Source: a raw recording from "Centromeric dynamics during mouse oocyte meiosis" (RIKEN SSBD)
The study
A collection of confocal time-lapses on SUMO, PIAS ligases, Sgo2 and PP2A at centromeres, and on centromeric cohesion, in mouse oocytes. This is one raw recording of several, not chosen for what it shows, and it may be uneventful.

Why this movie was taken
The oocyte expresses mNeonGreen-PIAS(dn)-Rec8f-CENP-C, a dominant-negative PIAS tethered to kinetochores through what is, by its name, a cleavable Rec8 fragment. Sibling movies use a version named non-cleavable (nc), presumably for comparison. Left: fluorescence, green the mNeonGreen fusion, magenta H2B-mCherry (chromosomes), a maximum projection of 10 planes 2.6 µm apart, so depth is lost. Right: transmitted light, middle plane only. 0.119 µm per pixel, field 30 µm; 145 frames about 5.58 min apart, 0 to 803.1 min. The stage at the first frame and any treatment times are not recorded. Jumps of the whole field are probably re-centring. Images are smoothed, gamma 0.8, with one fixed contrast per channel for this movie alone, so a weak channel can show mostly background and brightness cannot be compared across movies; bleaching is uncorrected. One frame is missing and black.

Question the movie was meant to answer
Where and when is the tethered fusion seen relative to the chromosomes, and how do the chromosomes behave over the recording?

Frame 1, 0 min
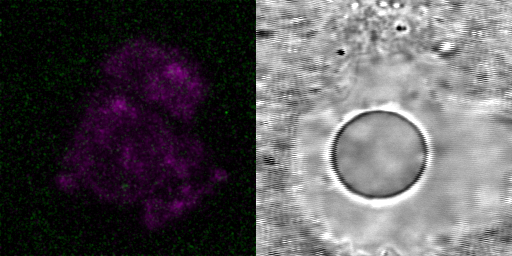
This mouse oocyte is still in prophase I, at the germinal vesicle stage; one frame cannot tell whether it is still arrested or has already been released to mature. Its intact nucleus surrounds a smooth, round nucleolus about 11 µm across, and the granular cytoplasm stays outside the clearer nucleoplasm. H2B-mCherry reports decondensed chromatin: broad, faint masses lie over and around the nucleolus and extend beyond it, with a few brighter patches that are probably clustered pericentromeric heterochromatin. No individual bivalents can be made out.

After the nuclear envelope breaks down, mouse oocytes normally condense 20 bivalents, build a spindle and align them. In anaphase I separase cleaves Rec8 cohesin along the arms, separating homologues, while Sgo2-PP2A keeps centromeric Rec8 dephosphorylated and protected, so sister chromatids stay paired until meiosis II.

The fusion should use CENP-C to bring a dominant-negative PIAS to kinetochores, probably to disturb SUMO ligase activity there. Its Rec8 fragment presumably lets separase release PIAS(dn) at anaphase I, whereas the non-cleavable version would stay attached. The comparison would then ask whether local SUMO control matters before or after separase acts.

For now the mNeonGreen signal is scattered speckle inside and outside the chromatin, with no convincing centromeric foci. The fusion may be scarce or still accumulating, or simply too weak to detect at this contrast.

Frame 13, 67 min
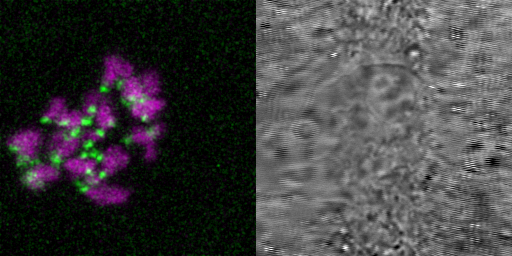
The oocyte has resumed meiosis I. Its nuclear envelope breaks down between 33 and 39 min: at 33 min the nuclear boundary and nucleolus are still sharp, whereas by 39 min the boundary is gone and only a shrunken, irregular nucleolar remnant is left, which has vanished by 45 min. CDK1 was probably already rising before this. The chromatin, which had still been faint and partly wrapped around the nucleolus, then compacts quickly into bright clumps. By 67 min these are chunky, partly separated bodies, presumably bivalents, still scattered with no metaphase plate.

The fusion reaches the chromosomes only after breakdown. It is faint at 45 min, forms bright irregular clusters by 50–56 min and compact foci by 61–67 min, many at the ends of chromosome bodies. This fits kinetochores, because mouse centromeres lie near chromosome ends. Loading within about a quarter of an hour suggests that mixing of cytoplasm and nucleoplasm, or CDK1-dependent kinetochore assembly, gives CENP-C its docking sites, though continuing synthesis of the fusion could contribute.

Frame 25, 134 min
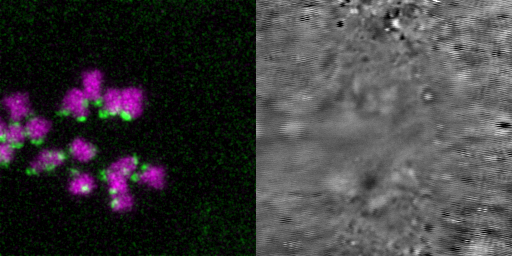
The oocyte is in prometaphase I, and its chromosomes are being spread out and condensed rather than aligned. The crowded mass at 67 min breaks into groups by 89 min, then more slowly into compact, often separate bodies around a chromosome-poor centre. Many fusion foci face that centre while the arms point outward, most clearly in the upper group. This resembles the prometaphase belt of mouse oocytes, in which chromosomes move along the surface of a still spherical spindle toward the rim of its future equator [PMC12457643]; here too kinetochores probably contact microtubules while chromokinesins push the arms outward. Microtubules are unlabelled, and projection could exaggerate the ring.

A granule-poor zone surrounds the chromosomes, with a sharp edge visible on and off from 73 to 112 min that is probably an organelle boundary or membrane remnant.

Around 100–123 min some bodies carry foci at opposite ends, as expected of bivalents with homologous kinetochores, but no plate has formed. The fusion stays kinetochore-bound, consistent with separase not yet being active. Some chromosomes extend out of the field, so they cannot be counted.

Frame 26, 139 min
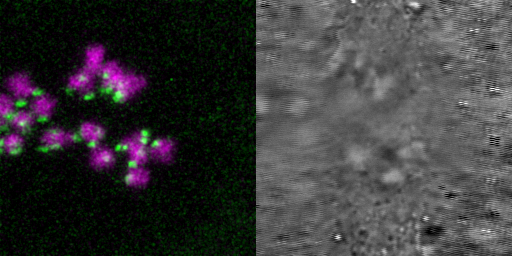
The oocyte remains in prometaphase I: its bivalents jostle and turn locally but do not congress. Most of the displacement is shared by all the chromosomes, by about 2-3 µm, so it is a shift of the field or the whole cell rather than transport. Within that shift, two lower neighbours draw closer by somewhat under 1 µm, the upper group changes shape, and the chromosome-poor centre persists. Such small independent movements probably reflect changing microtubule contacts and chromokinesin pushing, although rotation in depth could mimic them.

The fusion now marks two close pairs of foci, each about 0.8 µm apart, on different sides of one lower chromosome body. These are probably sister kinetochores of the two homologues of one bivalent, turned into a favourable view, although overlapping neighbours are possible. Sister kinetochores can be resolved while centromeric cohesion is intact, so this is not evidence of cohesion loss. The fusion remains kinetochore-bound elsewhere too, with no sign of release.

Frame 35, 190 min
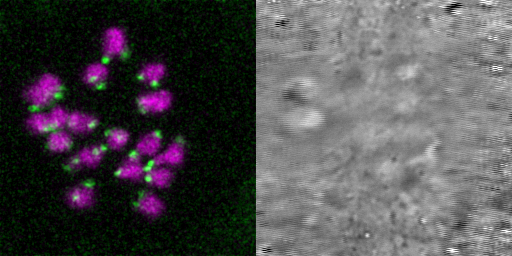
The oocyte stays in prometaphase I, and its chromosomes are now mostly individualised rather than aligned. The crowded upper group breaks up between 156 and 167 min. By 178-190 min its members stand well apart, and a lower body moves outward by about 2 µm relative to its neighbours. The ring loosens into a scatter, with one body now nearer the centre. Chromokinesin pushing on the arms and an enlarging microtubule array probably drive this, but rotation in depth could contribute.

With the chromosomes now apparently all in the field, about 17 bodies can be distinguished. Allowing for overlaps, such as the large body at the edge, this fits 20 intact bivalents and argues against widespread homologue separation.

The fusion remains in foci on the chromosomes. The outlying bodies carry them on their inward sides, so their kinetochores probably face the spindle while the arms are pushed away. Some foci look dimmer from 167 min, but focus or bleaching could explain that; persistent foci give no evidence of separase cleavage.

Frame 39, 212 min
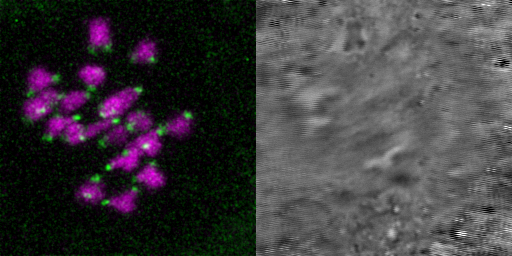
The oocyte is still in prometaphase I, but its spindle is probably becoming bipolar and starting to pull some bivalents along a shared axis. Bivalents fill the formerly chromosome-poor centre by 201 min. By 212 min several carry fusion foci at opposite ends along roughly the same oblique direction. One central bivalent appears to lengthen between 206 and 212 min, its foci moving from about 3 to 5 µm apart with chromatin continuous between them. That fits homologous kinetochores pulled toward opposite poles while arm cohesion resists, although rotation into the plane or an overlapping neighbour could exaggerate it. Faint parallel striations in transmitted light run in a similar direction, possibly spindle texture.

Peripheral bivalents lag: the two uppermost and two lowest mostly keep paired foci facing inward and their arms outward, probably contacting the spindle surface from the side. No plate has formed. The fusion stays in kinetochore-like foci, and no homologues clearly separate, so nothing suggests separase activation.

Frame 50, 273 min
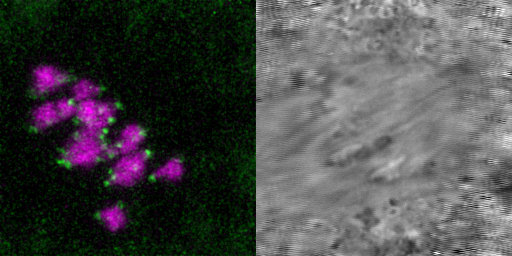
The oocyte is now in late prometaphase I: a bipolar spindle is gathering its bivalents into a loose equatorial band. The scatter narrows most between 223 and 245 min, and the band then keeps reshuffling. Striations in a granule-poor zone cross it obliquely, very probably spindle fibres, which supports the earlier guess of bipolarity. Many fusion foci lie along the band's two flanks, as expected if homologous kinetochores are pulled toward opposite poles while arm cohesion holds each bivalent together.

Alignment is incomplete but progressing. An upper outlier, still apart at 257 min, has joined the upper end of the band by 262 min. A lower one stays apart from 245 min with its foci facing the spindle, so it probably still has lateral or incomplete attachments. Another lies off to one side from 262 min. Fewer bodies can be distinguished at 273 min, probably through overlap or depth loss.

The fusion remains in foci and no homologues clearly part, so nothing yet suggests separase cleavage.

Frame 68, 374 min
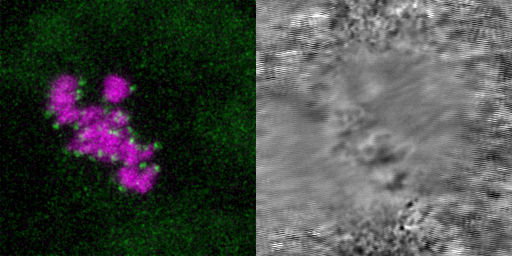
The oocyte progresses from late prometaphase to a near-complete metaphase I plate, as its bipolar spindle brings most stragglers to the equator. By 290 min many bivalents lie parallel to the spindle fibres. The lower outlier has rejoined the band, and the side one is incorporated between 307 and 340 min. Several bivalents are drawn out along the axis with fusion foci at their ends, as expected when homologous kinetochores pull toward opposite poles against intact arm cohesion.

Alignment is not stable. At 374 min one rounded body lies clear of the plate on one spindle side, with a focus facing away from the plate. It may be a bivalent losing attachment to one pole, a univalent, or a chromosome brought into view by spindle rotation; one projection cannot decide.

The fusion stays at kinetochores, while a faint haze grows in the cytoplasm outside the spindle, probably from continued synthesis. Homologues have not separated en masse, so release by separase is unlikely.

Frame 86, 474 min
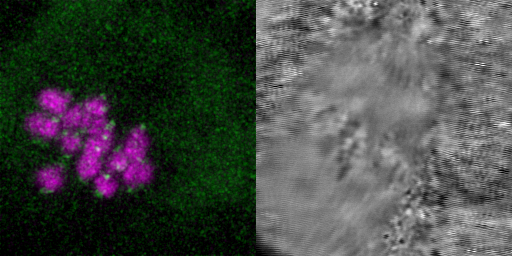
The oocyte's metaphase I spindle begins to turn, and its plate loosens in view, without a clear anaphase. The bivalent that stood off the plate at 374 min is back by 390–407 min, so its attachment was probably recoverable, and the plate stays about 7–8 µm wide until 435 min. The spindle fibres then steepen by some 20–25° between 435 and 474 min, so the spindle or the whole cell rotates. Over the same time a rounded body stands off the opposite side, from 441 min, and the band broadens to about 12 µm and splits into distinct bodies. Tilt of the spindle out of the imaged plane would spread the plate in this way; unstable attachments, with error correction releasing and remaking them, could also scatter bivalents. Fibres remain visible, clearly so at 457 min, arguing against wholesale spindle loss.

The fusion still marks kinetochores, and its foci dim gradually across the interval without a clear drop in number. Bleaching, depth loss, exchange or early separase cleavage could explain this. With no two homologue sets moving poleward, separase activation remains unproven; whether the outlier is a bivalent or a univalent is also unclear.

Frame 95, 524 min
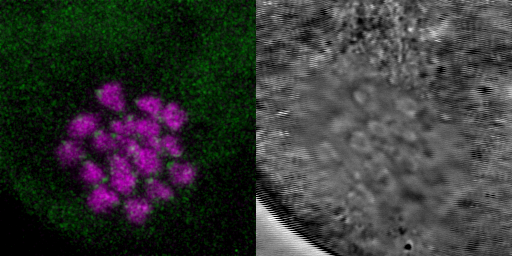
The oocyte's metaphase I plate has probably turned toward a face-on view rather than fallen apart. Its band, about 12 µm wide at 474 min, opens to 14–15 µm by 480 min and is a rounded array about 16 by 15 µm at 524 min. Elongated bivalents become mostly compact, round bodies, as expected when viewed end-on. The spindle striations, which at 480 min still point roughly at the nearest cell edge, fade and are gone by 502–508 min, consistent with fibres turning toward the optical axis. Spindle disassembly could also remove them, but the chromosomes keep an even, disc-like arrangement inside a granule-poor zone.

The cell edge enters the field, and the centre of the chromosomes comes closer to it, from about 17 µm at 491 min to about 15 µm by 508 min. The spindle may be moving toward the cortex, although its tilt and rotation of the cell could mimic this.

About 17 bodies can be distinguished, compatible with 20 bivalents allowing for overlap. However, homologues separating along the line of sight would be hidden in this projection, so anaphase cannot be excluded.

The fusion persists as faint foci beside or between chromosomes. Their weakening at 519–524 min could come from orientation, bleaching or loss, and does not establish separase cleavage.

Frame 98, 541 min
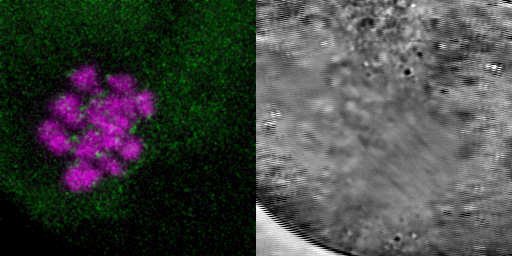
The oocyte still has a spindle, and its metaphase I chromosome array is probably tilting out of the face-on view in a new direction. Parallel oblique striations, lost at 502–508 min, are visible again in the granule-poor zone beside the chromosomes by 535–541 min, which makes wholesale spindle disassembly unlikely. They now run roughly along the nearest cell edge instead of toward it, about 70° from their direction at 474–480 min, so the spindle has probably swung to a new orientation rather than rocked back. Rotation of the whole cell could contribute. Over the same interval the array stays about 14–15 µm long but narrows the other way from about 15 to 11–12 µm, and central bodies merge into a crowded mass while many peripheral bodies keep their relative positions. Tilt would overlap chromosomes in projection, although some real tightening of the plate is possible.

No two homologue sets move apart, so anaphase I is not evident, though separation in depth could be hidden. Several fusion foci are distinct again at 530–535 min, beside or between chromosomes, and some remain at 541 min. Part of their earlier weakening was therefore probably orientation or focus, and complete release by separase has not occurred; partial loss cannot be judged.

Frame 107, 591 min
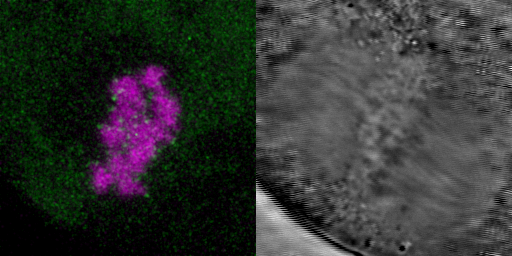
The oocyte still holds a bipolar metaphase I spindle, whose plate rocks before settling toward an edge-on view. The array narrows to about 9 µm at 552 min, with clear fibres beside it, opens again to about 12 µm by 569–580 min, and then closes to a single band about 15 µm long and 8–9 µm wide at 591 min. While it is open, several bivalents are foreshortened or drawn out obliquely, roughly along the spindle fibres. At 591 min fibres extend from both faces of the band, so most of these changes are probably spindle tilt, perhaps with some real loosening and tightening.

This view helps with the earlier worry that anaphase was hidden in depth: two widely separated homologue sets should now appear apart, but there is one plate. A narrow chromatin-poor slit near one end is more likely a gap between bivalents than early separation.

Fusion foci remain, faintly, within the band and along its flank, so separase has not released all of it. About nine hours after nuclear envelope breakdown, the oocyte may be nearing anaphase I or delayed by its spindle checkpoint; these frames cannot distinguish them.

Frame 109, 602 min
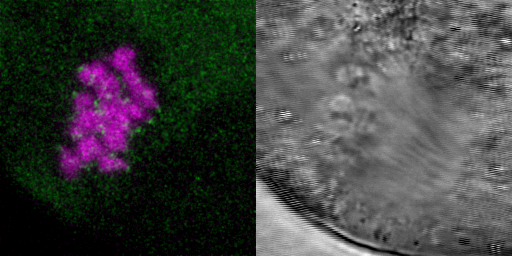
The oocyte is still in metaphase I, and its bivalents now lie more visibly along the spindle axis, probably under opposing pulls with arm cohesion intact. By 597–602 min the plate loosens slightly and its lower bodies stand out from one another. Chromatin along the outer side tapers toward one pole, with a fusion focus near its tip. More foci line that polar flank and others the opposite flank, as expected for homologous kinetochores facing opposite poles.

The chromatin-poor slit becomes clearer and runs roughly parallel to the fibres. Homologue separation should open a gap across them, so this strengthens my reading of a space between neighbouring bivalents. There is still no anaphase I.

The plate shifts by about 4 µm, but the cell boundary and granules move too, so true spindle migration is uncertain. Fibres are now clearest on one side, perhaps because the spindle has tilted through the imaged plane.

The foci look sharper at 597 min, probably through focus or orientation; substantial fusion remains kinetochore-bound, with no sign of full separase release.

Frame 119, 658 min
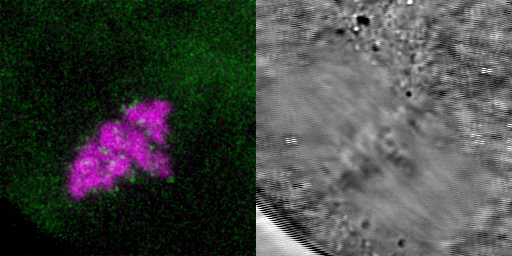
The oocyte remains in metaphase I, its bipolar spindle turning and tilting while opposing pulls stretch the bivalents. Between 602 and 613 min the plate and spindle fibres rotate together by roughly 25°, so the whole spindle, or the cell with it, turned rather than the chromosomes regrouping. At 608–613 min the fibres of one half-spindle fan together toward a focused pole roughly 14 µm from the centre of the plate, direct support for an organised spindle. At 630 min the view is nearly edge-on: a compact band about 6 µm wide carries fusion foci along both flanks, the clearest evidence yet that homologous kinetochores face opposite poles with arm cohesion holding.

The band widens to about 9–10 µm at 641–647 min, probably mostly through tilt, and stays near 9 µm at 658 min, when it is wedge-shaped because bivalents at one end have loosened. One of these tapers poleward along the fibres with a focus at its tip, while fibres extend from both faces of the plate.

Kinetochore-bound fusion persists and no homologue sets part. Anaphase I is therefore still absent over ten hours after envelope breakdown, which is late for many mouse oocytes but does not prove an arrest.

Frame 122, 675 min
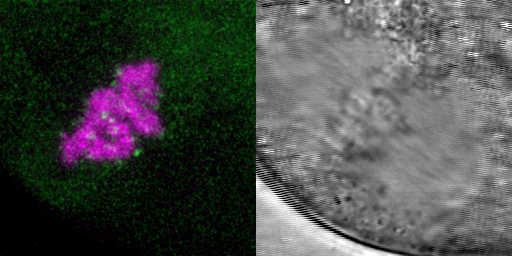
The oocyte remains in metaphase I: its spindle holds one plate under apparent opposing pulls and turns slightly, with local rearrangement. Between 658 and 669 min the plate and the spindle fibres turn together by about 10°, so the spindle or the cell rotated a little more. The chromosomes and the cell edge also shift together, so this is not spindle migration. The spindle axis, marked by fibres on both faces of the plate, still lies roughly parallel to the nearest cell edge.

Bivalents at one end stay drawn out along the fibres. The slits between neighbours open and close, with the upper one clearest at 669 min and much less distinct by 675 min. They run with the fibres rather than across them, so they still fit shifting gaps between bivalents, not homologue separation.

Fusion foci line the lower flank at 669 min, and by 675 min one bright focus sits just beyond the chromatin, probably a kinetochore pulled poleward ahead of its chromosome. Several others appear over the plate's interior, perhaps through tilt or bivalent turning. This persistence argues against full separase release.

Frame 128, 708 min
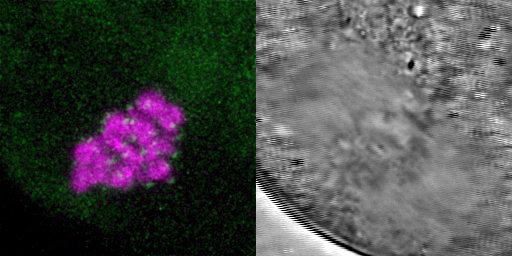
The oocyte is still in metaphase I: its spindle holds homologous kinetochores under opposing pulls, then the plate probably tilts partly toward face-on. At 680–686 min, fibres are clear beside the plate and bivalents lie along them as side-by-side bars, several with fusion foci near their ends. The slits between the bars run with the fibres, supporting gaps between intact bivalents.

Between 686 and 692 min the plate widens from about 8 to 10 µm and then stays near that width to 708 min, while its lower bodies become rounder and the fibres grow less distinct in the imaged plane. Foci once seen mainly along the flanks also appear over the interior, most sharply at 703 min. Tilt explains these changes together, though some bivalents may also be loosening or turning. No gap opens across the fibres, so anaphase I is not evident, although part of any separation could be hidden in depth.

Fusion persists at kinetochores about 11 hours after envelope breakdown, giving no evidence of full separase release. The prolonged metaphase could reflect checkpoint delay or low APC/C activity; neither is measured here.

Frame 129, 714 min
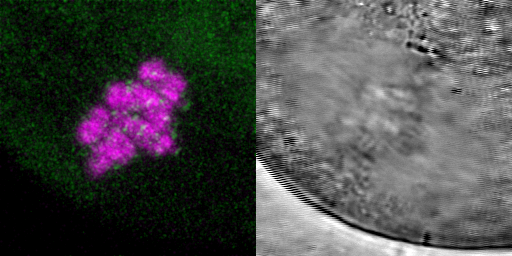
The oocyte remains in metaphase I, its bipolar spindle still holding the chromosomes in one broad array while neighbouring bivalents loosen from each other. Most of the roughly 3-4 µm displacement is shared with the cell edge, so it is not spindle migration. Within that shift the plate, the chromatin bars and the fibres all turn the same way by about 10°, so the spindle or the whole cell rotates. The crowded bodies at the end nearest the cell edge part into a rounded outer pair and a tapered group, and the slit beside the tapered group deepens. Most slits still follow the fibres, as expected for gaps between bivalents. The short gap beside the outer pair runs partly across them, but it is local and could be bivalent turning or tilt rather than early homologue separation.

Striations are clearer again on both sides of the plate, showing that the spindle persists and probably lies closer to the imaged plane. Fusion foci remain over the interior, with several just beyond the chromatin on one polar flank, so separase has not fully released the fusion.

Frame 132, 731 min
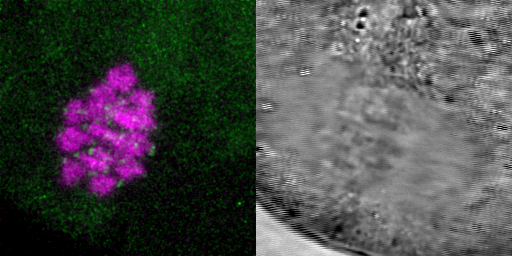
The oocyte remains in metaphase I: its spindle turns and probably tilts again, spreading the bivalents in view without parting homologues. The plate's long axis swings by very roughly 15–20° between 714 and 725 min, mostly by 719 min, and the chromatin bars and fibres lie at a shallower angle too, so the whole spindle or cell probably turned. The array broadens from about 9 to 11 µm and its edge bodies become rounder, as expected for bivalents seen more end-on. Fibres remain visible beside the plate, so the tilt is partial and some real loosening is possible.

The tapered group resolves into separate rounded bodies by 725 min. A body on the opposite flank stands apart at 719 min but is close to its neighbours again by 731 min, so that gap was not the start of anaphase. Central bars and slits still follow the fibres.

Fusion foci persist between bodies and just beyond the chromatin on one polar flank, including a close pair at 731 min that may be sister or neighbouring kinetochores. Full separase release remains unsupported.

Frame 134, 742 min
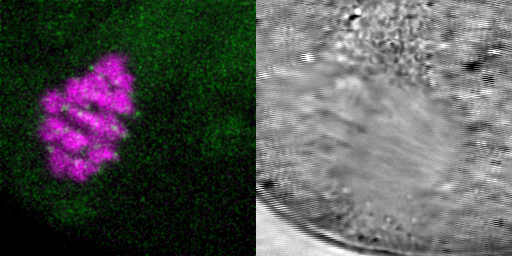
The oocyte remains in metaphase I: its spindle probably tilts back so that its axis lies closer to the imaged plane, and the bivalents show their lengthwise stretch again. By 742 min the edge bodies merge and the central ones become parallel bars, with a long slit beside the central bar. Sharp fibres extend from the plate at a similar oblique angle, somewhat steeper than before, so the spindle or cell also turns slightly.

One central bar, about 7 µm long, carries fusion foci near both ends, as expected of homologous kinetochores pulled poleward while arm cohesion holds, though two end-to-end neighbours could look the same. A body separated at 736 min rejoins by 742 min, so no lasting separation begins there, and no gap crosses the whole plate.

The plate moves about 2.5 µm, mainly along the spindle axis and parallel to the nearby cell edge. Unlike earlier shared shifts, the edge changes little, but cell rotation could mimic spindle movement. Fusion foci persist at the bar ends and just beyond one polar flank, arguing against full separase release.

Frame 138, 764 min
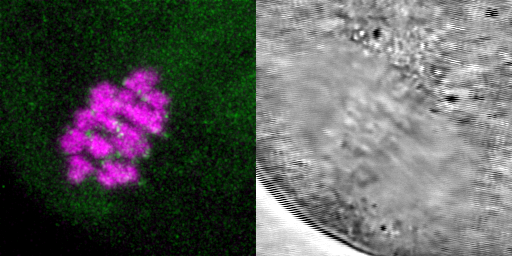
The oocyte remains in metaphase I: its spindle turns while the bivalents stay on one plate and loosen from their neighbours at both ends. The chromatin bars, the plate's long axis and the fibres all turn the same way, by roughly 10–15°, so the spindle or whole cell rotated. The plate also shifts about 3 µm, largely parallel to the nearby cell edge. The edge changes much less, but cell rotation could still mimic spindle movement.

The end body farther from the cell edge becomes rounder and most distinct at 758 min, then sits closer to its neighbours by 764 min. At the opposite end, a gap across the fibres, present by 747 min, widens between two bodies. It is local, so bivalent turning or tilt is likelier than the onset of anaphase.

At 758 min, fusion foci line both polar flanks, consistent with opposed homologous kinetochores. Interior foci at 764 min probably reflect orientation. Their persistence, about 12 hours after envelope breakdown, still argues against full separase release.

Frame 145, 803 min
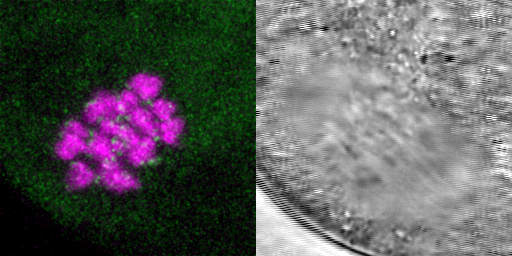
The oocyte ends the recording still in metaphase I: its spindle keeps the bivalents in one array while individual bodies loosen at its margins. The body farthest from the cell edge stands out from 775 min onward, and one on the polar flank protrudes from about 786–792 min, but the array as a whole stays about 15 by 10–11 µm. Tilt probably contributes, with weak or shifting attachments possible. Other gaps come and go: the body nearest the cell edge merges with its neighbours at 798 min and is separate again at 803 min. The chromatin bars keep their direction to within a few degrees, parallel to the fibres, and striations at 803 min show the spindle persists.

Fusion foci remain between bodies and just beyond one polar flank, brightest at 781 min, with a sharp one on that flank at 798 min. The fusion is thus seen at kinetochores from soon after envelope breakdown to the end, over 12.5 hours, with no evident anaphase I or full separase release. This movie therefore does not show its cleavage. Whether PIAS(dn), checkpoint activity, imaging stress or an unrecorded treatment causes the delay is unresolved.

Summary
The oocyte resumes meiosis I but does not visibly leave it. Its nuclear envelope breaks down at 33–39 min, chromatin compacts by 67 min, and bivalents spread around a chromosome-poor centre by 134 min, probably as kinetochores meet microtubules and chromokinesins push the arms outward. By 212 min, fusion foci at opposite ends of several bivalents suggest a bipolar spindle pulling homologues against arm cohesion. Spindle fibres then accompany a loose band (273 min) and a near-complete plate (about 340–435 min).

The plate broadens at 441–524 min, most likely because the spindle turns: fibres steepen, vanish and return by 541 min some 70° from their direction at 474–480 min, and a single edge-on plate reappears at 591 and 630 min. A focused pole is visible at 608–613 min. Turning, tilting and local loosening continue until 803 min. No anaphase I is evident over 12.5 hours after envelope breakdown. In five sibling movies, three with this fusion and two with the non-cleavable one, homologues separate about 6–9 hours after breakdown, so this cell is unusually late; the cause is not shown.

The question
This movie answers the question partly. The location and start are fairly clear. No convincing foci appear at 0 min; signal is faint at 45 min, clustered by 50–56 min and focal by 61–67 min. Foci then sit at chromosome ends (212 min) and along both plate flanks (630 and 758 min), as expected for kinetochores, although no independent marker confirms this. Dimmer foci persist to 803 min.

The chromosomes condense, spread, align and remain on one plate (591, 630 and 803 min). Release by separase is not answered, because no anaphase is seen. The gradual dimming is weak evidence for it: foci of two non-cleavable siblings fade similarly before their anaphase. One cell without an uninjected control cannot show what PIAS(dn) does.

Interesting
1. The oocyte keeps a spindle and one plate for hours while its siblings divide. Since three siblings with the same fusion reach anaphase under similar imaging, neither alone need block it; a checkpoint signal, higher fusion dose or damage in this cell could. The delay is fairly certain, its cause unknown. Compare expression level with anaphase timing across cells; measure Mad2 and securin, and inhibit Mps1.

2. Kinetochore foci weaken mainly between about 150 and 590 min and then level off or partly recover, while cytoplasmic haze rises mostly from 230 to 400 min, before and during the first plate. Bleaching with continued synthesis or exchange is simpler than cleavage, as the non-cleavable siblings fade too. Confidence in a separase-driven loss is very low. Use bleaching-corrected volumes, FRAP and a separase sensor.

3. The spindle axis points roughly at the nearest cell edge at 463–480 min, but runs roughly parallel to it from 541 min onward, with the chromosomes' centre staying about 14–15 µm from the edge. In other mouse oocytes the spindle migrates pole-first and most enter anaphase perpendicular to the cortex [PMC6168559], so this one may have lost its orientation during the delay. Confidence is low to moderate, because cell rotation, tilt and the single transmitted plane interfere. Image whole oocytes with tubulin and actin markers, and perturb formin-2.

